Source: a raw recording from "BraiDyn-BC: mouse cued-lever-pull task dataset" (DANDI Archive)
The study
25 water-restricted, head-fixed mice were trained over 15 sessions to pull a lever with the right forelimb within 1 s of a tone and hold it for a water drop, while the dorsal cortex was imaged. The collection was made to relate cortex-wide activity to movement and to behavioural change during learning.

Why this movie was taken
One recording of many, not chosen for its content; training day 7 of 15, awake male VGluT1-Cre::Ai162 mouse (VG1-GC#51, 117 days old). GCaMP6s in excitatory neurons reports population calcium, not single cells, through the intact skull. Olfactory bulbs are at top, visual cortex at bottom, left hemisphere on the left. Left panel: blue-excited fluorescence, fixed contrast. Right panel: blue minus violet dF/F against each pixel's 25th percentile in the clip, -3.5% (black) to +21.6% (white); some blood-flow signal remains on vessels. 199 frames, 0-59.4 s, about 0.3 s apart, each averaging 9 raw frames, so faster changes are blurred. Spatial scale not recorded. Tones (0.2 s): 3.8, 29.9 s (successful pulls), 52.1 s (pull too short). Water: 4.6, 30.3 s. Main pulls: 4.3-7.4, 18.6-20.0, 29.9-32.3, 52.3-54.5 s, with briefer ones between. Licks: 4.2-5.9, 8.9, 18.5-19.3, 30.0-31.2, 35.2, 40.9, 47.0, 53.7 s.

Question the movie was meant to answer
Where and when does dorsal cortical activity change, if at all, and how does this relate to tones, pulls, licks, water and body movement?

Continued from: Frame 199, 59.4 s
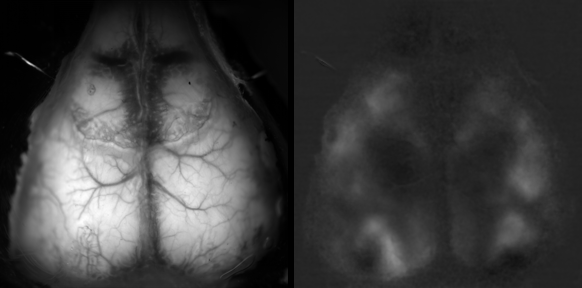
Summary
The dorsal cortex works as linked regions whose excitatory populations repeatedly trade activity, mostly in both hemispheres together. Frontal motor and lateral, probably whisker and face, areas often rise first. Activity then broadens around pulls or licks, passes to paired central somatosensory patches (probably hindlimb and trunk), and often to visual cortex, while frontal and lateral areas sink below baseline.

Versions of this sequence accompanied the main pulls at 4.3, 18.6, 29.9 and 52.3 s and brief uncued pulls at 9.1, 24.5, 35.0, 40.6 and 46.8 s, most of them with a lick. Central somatosensory cortex rose more on the left, as right-forelimb drive and feedback predict, at 4.3, 13.2, 18.6 and 40.6 s, but nearly equally at 29.9 s.

A different event at 12.0–13.8 s began in visual cortex, surged into frontal cortex, and reached the central patches last, during a brief uncued pull (13.2–13.7 s). The mouse therefore combines action-linked activity with strong self-generated states, while slow GCaMP6s decay prolongs each phase.

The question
The movie answers this partly. Activity tracks actions and body movement best: broad activation accompanies pulls with or without a tone (4.2, 18.9, 30.0, 35.4, 53.4 s). The central patches follow the load sensor closely (correlation about 0.9 over 2 s bins, and again in a resting recording of the same mouse), often staying high after lever release. Similar patches follow rewarded, uncued and unrewarded pulls (6.6, 21.0, 32.4, 54.6 s), so water is not required. Frontal-lateral build-ups come while the body is still (2–4, 28–30, 50–52 s), before tones and uncued pulls alike, so they suit preparation or whisking. No separate tone response can be isolated: frontal activity precedes all three tones, and tone, pull and lick nearly coincide. Image displacement stays near a tenth of a pixel or less and does not explain the rises. Three tones, 0.3 s averaging and residual blood signal limit firmer conclusions, and one session cannot show learning.

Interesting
1. The visual cortices surged before frontal cortex at 12.0–12.9 s, and central cortex joined by 13.8 s with a brief pull. This could be an arousal-related wave that ended in movement, or an eye or whisker movement. The order is clear, the cause uncertain. Pupil and face video with unaveraged frames, then local silencing of visual cortex, would test it.

2. The olfactory bulbs were low during many frontal-lateral build-ups and early licking (4.8, 28.8, 40.2, 51.3 s) and high later, around the central and posterior phases (6.6, 21.3, 37.5, 55.8 s), but also dipped without licks (27.9, 58.2 s). Breathing or sniffing may be reorganised around action. I am moderately sure of the pattern, not its cause. Nasal airflow recording would test it.

3. The right central patch dominated late in several sequences (21.3, 25.8, 48.6, 55.8 s), ipsilateral to the pulling limb, but not after every one. It may report a left-leg or trunk adjustment. I am fairly sure of the asymmetry and unsure of its meaning. Paw-force sensors and touch mapping of hindlimb and trunk cortex would test it.

